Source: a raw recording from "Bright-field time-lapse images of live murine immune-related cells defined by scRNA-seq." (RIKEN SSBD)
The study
Single live mouse cells were filmed in bright field, then isolated with an automated cell picker and profiled by single-cell RNA sequencing, which gave each cell its type. One set covers three cell lines (T cell, leukemia, hematopoietic progenitor); the other covers primary peripheral blood mononuclear cells (CD4+ T, CD8+ T and B cells).

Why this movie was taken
It is one of many single-cell recordings in the collection, which pairs live images with sequencing-defined types; it was not chosen for any event. It shows one primary blood CD4+ T cell. No treatment, stimulus or control is recorded; medium, temperature and substrate are unknown. Nikon Ti2-E, 20x objective, one focal plane, no fluorescent marker: grey levels are optical contrast and depend on focus. 30 frames, 1 min apart, 0 to 29 min. The field is a 32 x 32 µm crop, enlarged 4x (0.08 µm per pixel as shown; original sampling 0.32 µm), with fixed contrast and no frames dropped or averaged. The crop appears to be re-centred on the cell in each frame (inferred), so travel across the dish cannot be read. Any other cell in view is of unknown type.

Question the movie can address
What do the cell's outline, shape and optical texture look like over 29 min, and do they change?

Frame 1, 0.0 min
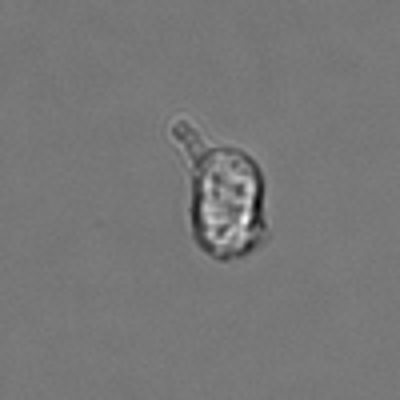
This CD4+ T cell is polarised, not resting as a sphere. Its body is drawn out to roughly 9 by 5.5 µm, with a blunt stalk about 4 µm long and 1–1.5 µm wide leaving one shoulder. Near the opposite end, a short spike and a faint thin fringe suggest a small sheet of membrane.

In other work, blood T cells are mostly nucleus, wrapped in thin cytoplasm under an actin cortex. Rac-driven actin polymerisation pushes out a leading edge, while Rho signalling and myosin II shape and detach the rear, a uropod rich in ERM-linked adhesion molecules that holds the centrosome behind the nucleus (PMC2808253). This amoeboid machinery lets T cells scan other cells for antigen.

The stalk is probably a uropod, which would make the fringed end the front, giving the "hand-mirror" form of a motile lymphocyte. It could instead be a forward protrusion, a retraction tail or an attached fragment, and one frame cannot decide. The continuous cell edge gives no sign of rupture. The mottled interior probably mixes chromatin and organelles, but without a label I cannot assign the spots.

With no stimulus recorded, the movie tests whether this polarity persists, remodels or collapses over 29 min. Re-centring holds the cell in mid-field, so migration has to be read against the faint background rather than from the cell's position.

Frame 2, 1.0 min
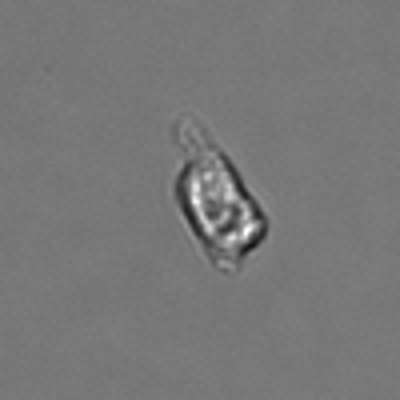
The T cell crawls with its stalk trailing, advancing about 14 µm, more than its own length, in one minute. Measured against the stationary background, the step lies within 10–20° of the line from stalk to body, with the fringed end leading. This is much stronger support for the front-and-uropod reading than shape alone, although passive drift could add to the distance.

It remodels its cortex on the way but keeps its long axis, so its polarity is dynamic rather than a fixed distortion. The smooth oval body has become angular, with one flank straightened, the other slightly indented and a bulging corner beside the far end. This probably reflects uneven actomyosin tension redistributing cytoplasm around a stiffer nucleus, although rolling of the cell could add to it.

The stalk is paler, with a broader junction to the body. It may have thinned or simply left the focal plane, so I would not call it retraction. At the leading pole, a pale, blunt projection about 1.5–2 µm long now extends, while the earlier spike is no longer seen. Its low contrast suggests thin, organelle-poor cytoplasm, as in an actin-driven lamella or a small bleb. The coarser interior could reflect organelle movement, rotation or focus.

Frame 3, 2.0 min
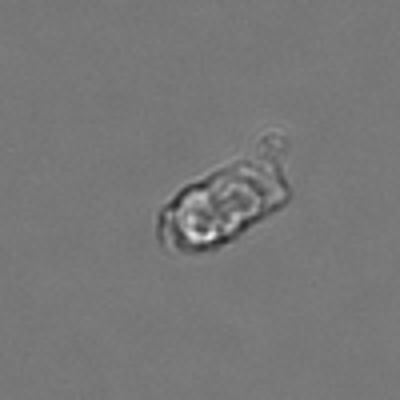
The T cell steers, swinging its long axis by roughly 80° in a minute while keeping its two unlike ends. It also travels about 10 µm, along a path bent 25–30° toward its new front, and the knob is carried some 12 µm with it. A cell pivoting on a fixed attachment would not do this, so active steering is the simplest reading. Loss of the old stalk and growth of a new one is less likely but possible within the 1 min gap.

A blunt appendage still leaves one corner, and a thin crescent of membrane about 1 µm wide caps the opposite, leading end. The stalk now looks like a rounded knob about 2 µm across, which fits a uropod shortening, or a stalk seen more end-on. The crescent, replacing the blunt projection, looks more like a thin lamella.

The body has lengthened to about 10–11 µm, with paler, angular cytoplasm near the knob. Two rounded domains inside may be nuclear lobes, or nucleus and organelles; focus or rotation could also reveal them.

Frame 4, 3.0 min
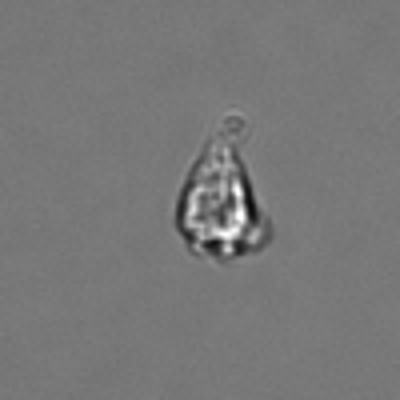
The T cell swings its axis back by about 50°, undoing much of its last turn, while advancing nearly 10 µm with its broad end leading. It now concentrates its bulk at the end opposite the knob and narrows toward it, turning the blocky body into a teardrop about 10 µm long and 6–6.5 µm at its widest. The angular shoulder beside the knob has gone and the knob lies almost in line with the long axis. Actomyosin contraction around the rear would probably give this shape, squeezing nucleus and cytoplasm forward, and it strengthens the uropod reading. A fixed tether at the knob is unlikely, because the knob moves about 10 µm along with the body; a cell rolling to show another side could look similar.

At the broad end, the thin crescent has given way to a rounded lobe projecting about 1–1.5 µm from one corner and a smaller one at the other. These could be blebs driven by internal pressure or folds of a ruffling lamella.

The knob looks smaller, and its neck is too faint to see directly. The two inner domains are no longer distinct, so they were probably not fixed nuclear lobes, though focus may contribute.

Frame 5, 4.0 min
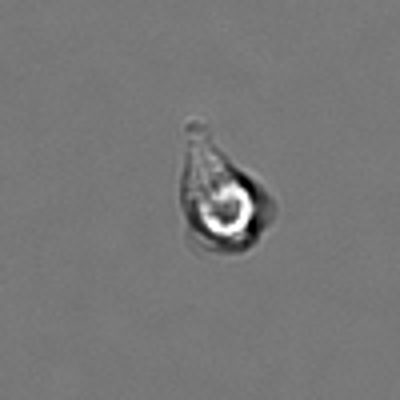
The T cell is separating into a rounded front compartment and a thin tapering rear, a sharper polarity than the teardrop of a minute ago, and it advances about 13 µm with the rounded end leading. Two nearly straight sides now converge on the knob. This makes it more likely that the knob is part of the cell, and answers my earlier doubt about its neck. The taper is pale with faint lengthwise streaks, probably thin cytoplasm drawn out behind the nucleus by rear contraction and by drag at the knob. The knob is not anchored, since it travels as far as the body does.

The bulk has rounded and now shows a strong ring about 4.5 µm across. The nucleus probably fills much of this region, but a thicker cell body acting as a lens, or a focus shift, could produce the ring.

The long axis swings back another 25–30°, restoring the heading of the first minute. The larger lobe turns with it, becoming smooth and broad-based, so it is probably the same protrusion persisting beyond a minute. That duration fits a lamella somewhat better than a fleeting bleb. A thin fringe beside the broad end shows that protrusion is not confined to one site.

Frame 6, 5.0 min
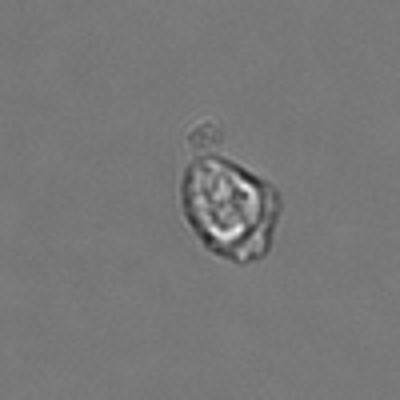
The T cell keeps its front-rear axis this minute and travels almost exactly along it, about 14–15 µm, its longest stride so far, while rebuilding both ends: the drawn-out rear fills into an oval, and the front gains a continuous margin of thin cytoplasm. The two straight sides that converged on the knob are gone, leaving a broad, rounded shoulder. Stretched cytoplasm has probably recoiled as rear tension relaxed, or the nucleus has slid back into the taper.

At the front, the separate lobe and fringe are replaced by a scalloped skirt about 1.5–2 µm wide, clearly bounded from the main compartment. This looks more like a ruffling lamella than isolated blebs.

The strong ring has broken into two arcs around a mottled interior about 7 by 6 µm, so the ring did not measure the nucleus. A flatter cell would focus light less, but a focus shift could do the same.

The knob is now paler, granular and 2–2.7 µm across, with no clear bridge to the body. Yet it has moved about 15 µm in step with the cell, so a thin or out-of-focus neck probably still joins them; a loose fragment would be expected to lag.

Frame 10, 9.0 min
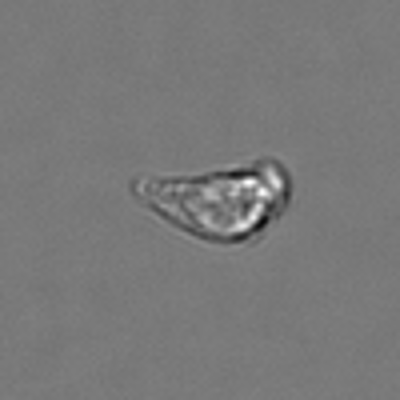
The T cell crawls on with the same front and rear for these 4 min while both ends remodel. It covers 11–14 µm in three of the minutes but only about 5 µm from 7 to 8 min. It then stretches to about 12.5 µm by 5 µm and swings its axis 50–60° in the last minute. At the front, the scalloped skirt splits into two corner lobes, folds back toward the body by 7 min, regroups as small lobules at one corner, then becomes a smooth cap. Recurring protrusion at the leading pole suggests a standing site of actin assembly, though blebbing may contribute; the slow minute follows the folded skirt, so a weaker front may have driven it less. The turn goes toward the corner that held the lobules and the path bends the same way, which favours active steering over passive pivoting, but that is one instance.

At the rear, the body first draws to a point at the knob, then broadens and finally tapers without a gap to its tip. The knob is therefore probably the tip of this tail, supporting a uropod that shortens and re-extends as it is carried along. An inner boundary sets off about 3 µm of granular rear cytoplasm, probably organelles trailing the nucleus, although no marker identifies either.

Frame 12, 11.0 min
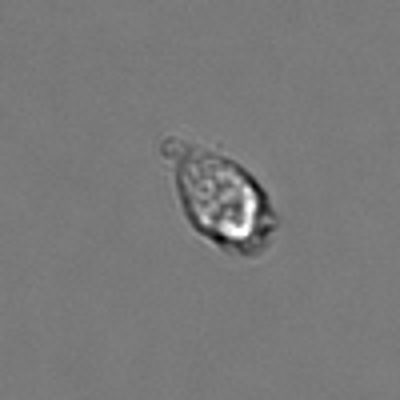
The T cell steers again while crawling fast, 12–13 µm in each minute with the same front leading, and this time the protrusion visibly precedes the turn. By 10 min the smooth front cap has spread into a lobe plus a granular skirt, up to 2–2.5 µm wide, wrapping toward one flank. By 11 min the long axis has swung about 50° toward that flank, the path has bent nearly 40° the same way, and the skirt has shrunk to two irregular lobes. A tiny speck that lay ahead of the cell at 10 min is beside its rear flank at 11 min, so the cell has crawled past it. This is a second instance favouring steering, probably by local actin assembly biasing the front; pivoting in place does not fit a cell that moved more than its own length.

The rear first narrows to a short stalk ending in the knob, as the bulk rounds up ahead of it. It then fills into an oval about 6 µm wide, with the knob on a brief neck. The taper-then-fill sequence of 4–5 min thus recurs, suggesting repeated rear contraction and relaxation. The visible junction further supports the knob as a uropod tip. Granular contents now reach the rear, so the organelle-rich zone proposed at 9 min is no longer distinct; rotation or focus may contribute.

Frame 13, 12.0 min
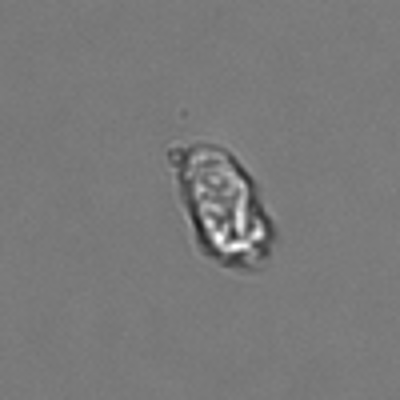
The T cell slows sharply but keeps crawling with its front leading, advancing about 4 µm along its axis after 12 µm the minute before. The tiny speck beside the rear flank at 11 min now lies about 2–2.5 µm behind the cell; it moves exactly with the background texture, so it is stationary and the cell has left it behind.

The knob follows the body, moving as far as the cell does, shrinking to about 1.5 µm and drawing against one rear corner without its neck. That fits a contracting uropod carried forward, rather than a fixed tether.

The body narrows to about 5 µm with nearly parallel flanks, and its axis turns only 15–20°. At the front, one corner lobe is now broader and thicker beside a sharp inner boundary, suggesting that cytoplasm has filled a protrusion next to the main compartment. Folding or focus could also contribute. The loss of the broad frontal skirt a minute earlier may explain the slower advance.

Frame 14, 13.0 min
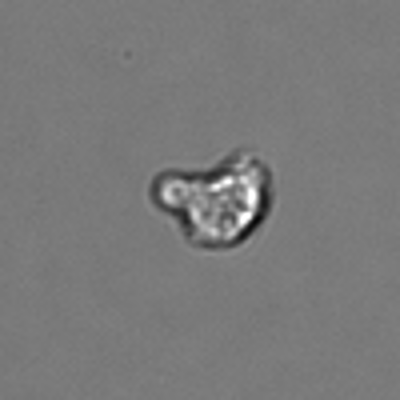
The T cell contracts its length into a compact half-moon and swells its rear knob while crawling on about 6 µm, still straight along its earlier heading. That is somewhat faster than in the previous minute, though well below its quickest strides, and within the range of T-cell crawling reported elsewhere.

The knob widens from about 1.5 to nearly 3 µm and joins the body by a broad neck with an unbroken edge. This is the clearest evidence yet that it belongs to the cell. It also travels roughly 2 µm farther than the cell's centre, so the rear is catching up with the body. Contraction probably did this and drove cytoplasm into the uropod, although a bleb or a new bulge at the same rear corner could look similar.

The knob-to-body axis swings about 35° toward the side that carried the thick front lobe, a third turn matching an earlier protrusion, although the path itself has not yet bent. An irregular, thin ruffle now sits at the corner farthest from the knob, probably renewed actin assembly, while the rest of the front is smooth and convex.

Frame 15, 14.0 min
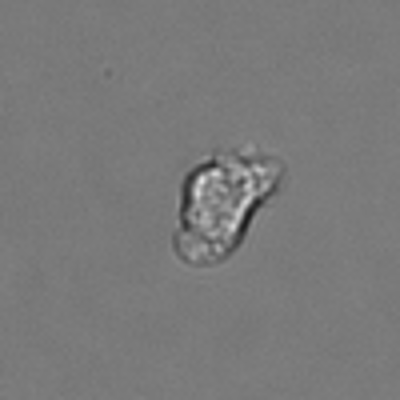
The T cell probably redirects its front toward the ruffling corner and withdraws its knob, so no separate uropod stands out this minute. The small ruffle has grown into a granular, thin-edged protrusion 2-3 µm long, and the cell has lengthened to about 11 by 5-6 µm along a new axis ending there. A turn toward the earlier protrusion again favours steering by local actin assembly.

If the distant particle is the same and stationary, the cell's centre moved about 2-3 µm toward that corner, more slowly than before, while the ruffling edge advanced roughly 4 µm.

The opposite end is now a pale, smooth lobe about 4 µm wide, with a weaker edge than the mid-body, probably thin cytoplasm. It could be the knob swung round and broadened. By the particle, though, it lies near the former convex front margin, so that margin may instead be becoming the rear as contraction draws the knob into the body. My treatment of the knob as a continuous rear marker is therefore less secure.

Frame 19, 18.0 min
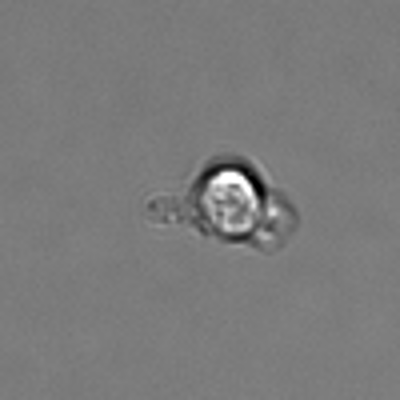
The T cell keeps crawling at 10–12 µm each minute even as it rounds its main compartment, so the rounding does not stop it or erase its polarity. By 15 min it had stretched to about 12 µm, with a faint tail where the pale lobe had been, and had moved about 11 µm toward its narrow, ruffle-edged end. That makes the pale lobe the rear at 14 min. It then turned 60–70° by 16–17 min, with the path following, becoming wedge-shaped with a scalloped ruffle opposite its tail.

The abrupt change comes after 17 min. The body contracts to about 6–7 µm inside a strong ring, leaving a granular tail about 4 µm long and a frontal sheet 2.5–3 µm deep, so the cell's full length barely changes. Actomyosin contraction probably gathered the nucleus and cytoplasm into a taller dome, while both thin ends stayed extended. During that minute the cell still advanced about 12 µm along its tail-to-front axis, which argues against arrest, although partial detachment cannot be excluded. A focus shift could exaggerate the ring, but would not explain the shortened body. Granules in the tail suggest organelles in a uropod.

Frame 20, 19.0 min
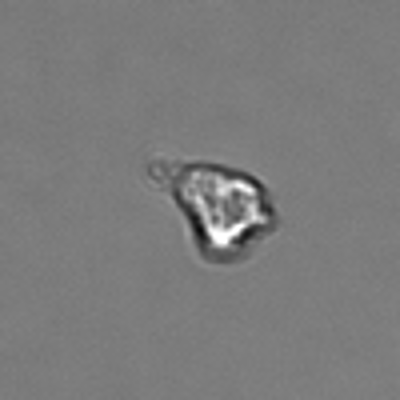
The T cell reverses its rounding within a minute and spreads again while advancing about 12–13 µm, so the dome at 18 min was a brief contraction, not a collapse of polarity or a halt. Its ringed body opens into an angular wedge about 8 µm across, probably as cortical tension eased and cytoplasm flowed into the frontal sheet. That sheet is now two blunt corners about 5 µm apart with an indented margin between them, and only one keeps a broad, thin fringe about 1.5 µm wide. Local actin assembly probably continues there, while the margin between the corners has lagged or been pulled in.

At the rear, the 4 µm tail shortens to a knob of about 2 µm beside a smaller lobule, and granules now fill the adjoining body. The uropod has probably been drawn in, organelles included, although rotation or focus could also reveal those granules. The axis turns roughly 30° toward the fringed corner and the path bends about 40° the same way, which fits steering.

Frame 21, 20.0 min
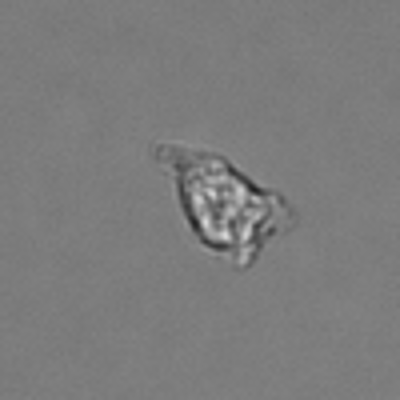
The T cell continues to spread out of its 18 min contraction and advances about 11 µm along its axis, while its main protrusive site has probably moved across the front. The corner that held the broad fringe is now a smooth, rounded margin, while a very thin, faint sheet reaches about 2 µm beyond the opposite corner. A finger-like lobe, roughly 2 µm long, projects between them. Actin assembly probably faded at one corner and strengthened at the other; the lobe could be a folded remnant of the old fringe or a new ruffle. The cell has turned only 5–10° further toward the formerly fringed corner, and its path hardly bends, so this minute weakens the idea that a protrusion reliably predicts the next turn.

At the rear, the knob and lobule give way to a pale, tapering tail about 3 µm long, continuous with one flank, so the uropod has re-extended rather than staying drawn in. The bright inner arcs dissolve into mottling across the body, consistent with a flatter cell, although a focus shift could contribute.

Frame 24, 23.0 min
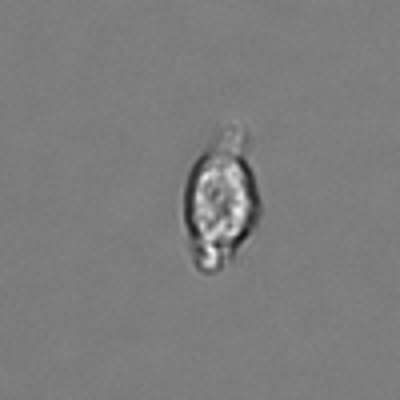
The T cell crawls with its tail trailing while its front reorganises, and it turns about 50–60° in three minutes, about half of it in the last. It covers only about 6 µm by 21 min, then 10–11 µm in each of the next two minutes. The turn goes toward the corner that held the finger-like lobe; the thin sheet I picked at 20 min as the main protrusive site lost out. By 21 min that sheet has shrunk to a small fringe and the lobe's side has filled into a broad, rounded front, probably because competing actin assembly settled on one site.

The tail shortens to a 1 µm knob, then by 22 min becomes a pale, blunt extension about 4 µm long as the cell stretches to 13–14 µm. The tail tip itself moves about 9 µm that minute, so the rear is dragged and lags slightly behind the body rather than being held fast.

By 23 min the main body has contracted to a dark-edged oval about 7.5 by 6 µm, and the tail has narrowed. A thick knob about 2 µm wide now projects from the front, probably a bleb forced out by contraction or a folded lobe. It resembles the earlier uropod knob, but the cell is still travelling toward it and away from the tail, so a polarity reversal is unlikely.

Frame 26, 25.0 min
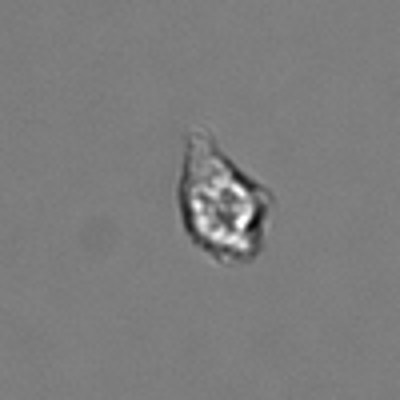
The T cell makes some of its longest strides, 13 and then 14 µm in a minute, keeping its tail behind and rebuilding a broad front opposite it. By 24 min the thick knob is gone and a thin membrane fringe about 1–1.5 µm deep wraps that pole, which fits a folded lobe or bleb giving way to a lamella. The tail's base fills into a continuous taper while a bright crescent marks the front of the main compartment, probably thick cytoplasm and nucleus packed behind the lamella.

By 25 min the crescent breaks into mottling as the cell spreads to about 7.5 µm wide; the fringe shrinks to a scalloped margin and a small corner lobe. The axis turns only 20–25°, away from the corner where the 24 min fringe reached farthest, and the path bends the same way, again weakening protrusion as a predictor of turning.

A very faint, out-of-focus object shifts rearward by the same distance as the background texture, so it is stationary and the shift records the cell's forward crawl.

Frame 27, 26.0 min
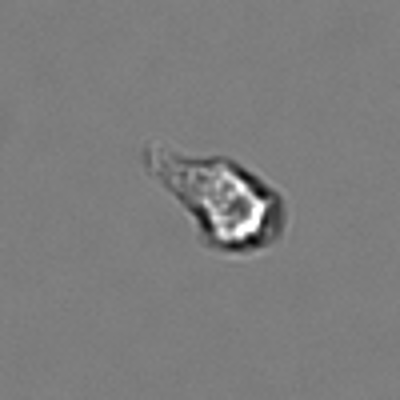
The T cell stretches and narrows again while turning and advancing about 12 µm, with its tail still opposite a broad leading front. It lengthens from about 11 to 12.5 µm, narrows to roughly 6 µm, and swings its axis 35–40° toward the small corner lobe seen at 25 min; its path bends about 30° the same way. That side now carries a smooth, thin sheet about 1–1.5 µm deep, so local actin assembly probably expanded the lobe and drew the front toward it. This again fits steering, although the turns at 20 and 25 min show that protrusions do not always win.

Behind the sheet, the bright crescent last seen at 24 min returns, probably as nucleus and thick cytoplasm bunch forward; a focus shift could exaggerate it. The rear draws out into a granular taper with a pale, slightly flared tip, fitting a uropod that holds organelles. The tip travels about 11 µm, only slightly less than the body, so the tail is stretched by lagging behind rather than by staying stuck to one spot.

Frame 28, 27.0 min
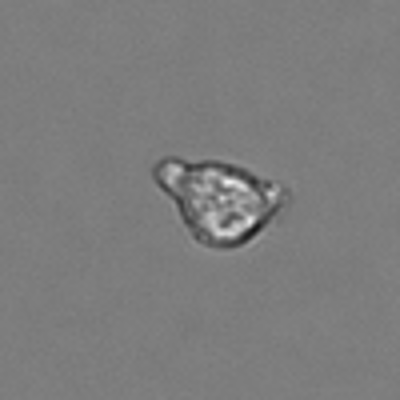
The T cell draws in its tail and broadens, repeating its stretch-then-gather cycle without giving up its rear pole, and slows to about 7 µm in the minute. It shortens from about 12.5 to 10.5 µm and widens to roughly 7 µm, while the pale, granular taper becomes a smooth, rounded knob about 2 µm across with a continuous edge into the body. The rear tip moves about 2 µm farther than the cell's centre, so this is true rear retraction, not just a change of outline. Any rear adhesion probably released as myosin-driven contraction pulled the uropod in, pushing cytoplasm into its tip. A pressure-driven bleb at the rear could look similar. The knob's even contents suggest that the granules moved into the body, although focus may hide them.

At the front, the smooth sheet has mostly disappeared, leaving a granular lobe about 1.5 µm across at one corner and a straight, sharp margin beside it. The sheet probably folded back or retracted, with actin assembly now limited to that corner, which may explain the slower advance. The bright frontal crescent breaks into mottling, as at 25 min, consistent with a flatter cell or a focus shift. The knob-to-body axis barely turns, so this lobe has not yet redirected the whole cell.

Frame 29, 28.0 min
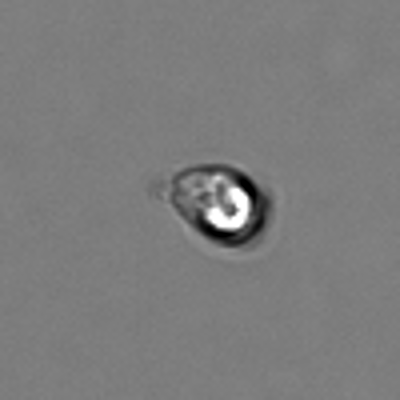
The T cell gathers itself again, drawing in its rear knob and heaping its bulk toward the front, while its rear pole holds and it advances about 7 µm. The body shortens from about 10.5 to 8 µm and narrows to roughly 6 µm, and the 2 µm knob becomes a broad, rounded rear. Myosin-driven contraction probably completed the uropod retraction seen at 27 min and pushed the nucleus and thick cytoplasm forward. A very bright crescent with a dark rim now marks the front half, while the rear stays mottled. That half may be taller or partly lifted off the substrate; a focus shift could exaggerate the contrast, but not explain the shorter outline.

A faint granular wisp, 1.5–2 µm long, lies just behind the cell, perhaps a thin retraction fibre or shed membrane.

The front corner lobe has gone, leaving only a narrow shelf of thin cytoplasm. The cell's axis turns little, 5–15°, but its path bends about 35° toward the side that carried the lobe, so the lobe may have steered the advance before it was withdrawn.

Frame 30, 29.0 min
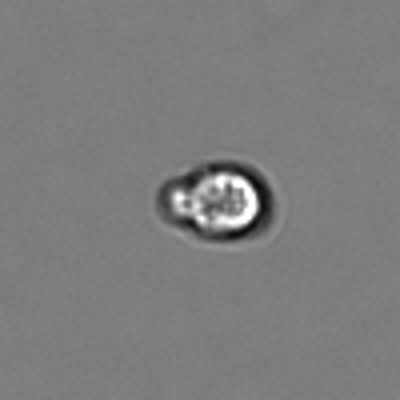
The T cell rounds its main compartment but keeps two unlike ends, pushing a broad rear knob out again a minute after drawing it in. The body is now a dome about 6.5 µm across, ringed on almost every side, and a lobe 3.5–4 µm wide extends about 2.5 µm behind a shallow waist. Cortical contraction probably squeezed cytoplasm, and perhaps organelles, back into the uropod, since the lobe holds bright and dark spots; a rear bleb could look similar. The wisp behind the cell is gone, perhaps absorbed or hidden by the lobe. A focus shift may thicken the dark rim, but would not create the waist.

The front is smooth with no clear lamella, so actin-driven protrusion has probably paused. The cell still shifts about 7 µm, slower than most earlier strides. Its axis turns about 25–30° one way while its path bends about 30° the other, so this turn does not fit simple steering, and some of the last step may be passive drift of a rounded, loosely held cell.

This resembles the 18 min contraction, which reversed within a minute without slowing the cell, but here the recording ends. Over 29 min the cell travelled about 300 µm along a winding path, and its polarity remodelled and turned repeatedly without visibly collapsing. What triggered those changes remains unknown.

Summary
This CD4+ T cell behaves like a motile lymphocyte, crawling fast with one end leading while constantly rebuilding both ends. Measured against the stationary background, it covers about 300 µm of path and 230 µm net in 29 min, averaging about 10 µm/min (2–15 µm per minute). Nearly every step lies within about 40° of the line from rear appendage to body, with the appendage trailing. Primary T cells elsewhere move at 13–15 µm/min toward SDF-1 (PMC2845813). In other T cells, Rac-driven actin pushes out the front, and Rho signalling and contraction manage the uropod (PMC2808253). No marker shows either here.

The cell starts as a "hand-mirror" with a stalk (0 min), probably the uropod. It turns sharply by 2 min, swings back by 4 min, then fills its rear and grows a scalloped frontal skirt by 5 min. From 11 to 14 min it slows, to about 2 µm in the last minute, then sets off on a heading well over 90° from its earlier one. The identity of the rear is least certain at 14 min.

The cell gathers into a dome at 18 min without slowing, spreads again by 19 min, and reaches 13–14 µm at 22 min. A tail persists from 23 to 26 min, then is drawn in as the cell slows to about 7 µm/min. At 29 min the body is rounded again, with a broad rear lobe. The trigger for these changes is unknown.

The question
Yes, outline, shape and optical texture all change, usually within a minute. The movie answers this clearly for outline and shape. The cell goes from an oval with a stalk (0 min) to a skirted oval (5 min), an elongated form with a ruffled corner (14 min), an oval with thin and thick appendages (23 min) and a ringed dome with one lobe (29 min).

Texture is only partly answered. It alternates between mottling and bright arcs or rings, but one focal plane cannot separate cell height, organelle movement and focus. Although the view follows the cell, its travel can be recovered from the background texture, with which small specks move exactly. Some of that travel may be passive: a round B cell in the same field shifted at a similar rate in a similar overall direction. But the two cells' minute-by-minute steps were unrelated, and this T cell's steps turned with its own axis, including two minutes against that drift. One cell cannot show what is typical of CD4+ T cells; three other T cells sampled from the collection were rounder and slower.

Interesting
1. The cell gathers and re-spreads without stopping. Rounding at 18 min reverses by 19 min, and the cell covers about 12 µm in each of those minutes. The similar dome at 29 min comes with slower movement, and its outcome is unseen. Pulses of myosin contraction or partial detachment could cause this. I am confident of the shape changes and the steps, but not of the cause. Myosin reporters, contact-area imaging and ROCK or myosin inhibition would test it.

2. Protrusions often precede turns toward them. Examples include 10–11, 13–14 and 25–26 min, and the path also bends toward the 27 min lobe, whereas the sheet at 20 min and the fringe at 24 min did not win. Competing actin sites could steer the cell. Confidence is low to moderate, because I matched protrusions by eye afterwards. Faster imaging of F-actin, with blind scoring against random turning, would test it.

3. The rear appendage shortens and re-forms while being carried along. It appears as a stalk, knob or tail, sometimes with granules, and its tip usually moves nearly as far as the body each minute, so it is dragged rather than anchored. A uropod could do this, though blebs could mimic its shape, and its identity across 14 min is unsure. Confidence is moderate to high that it is the rear, because the cell moves away from it. Labelling ERM proteins, mitochondria and the centrosome would test whether it is a uropod.

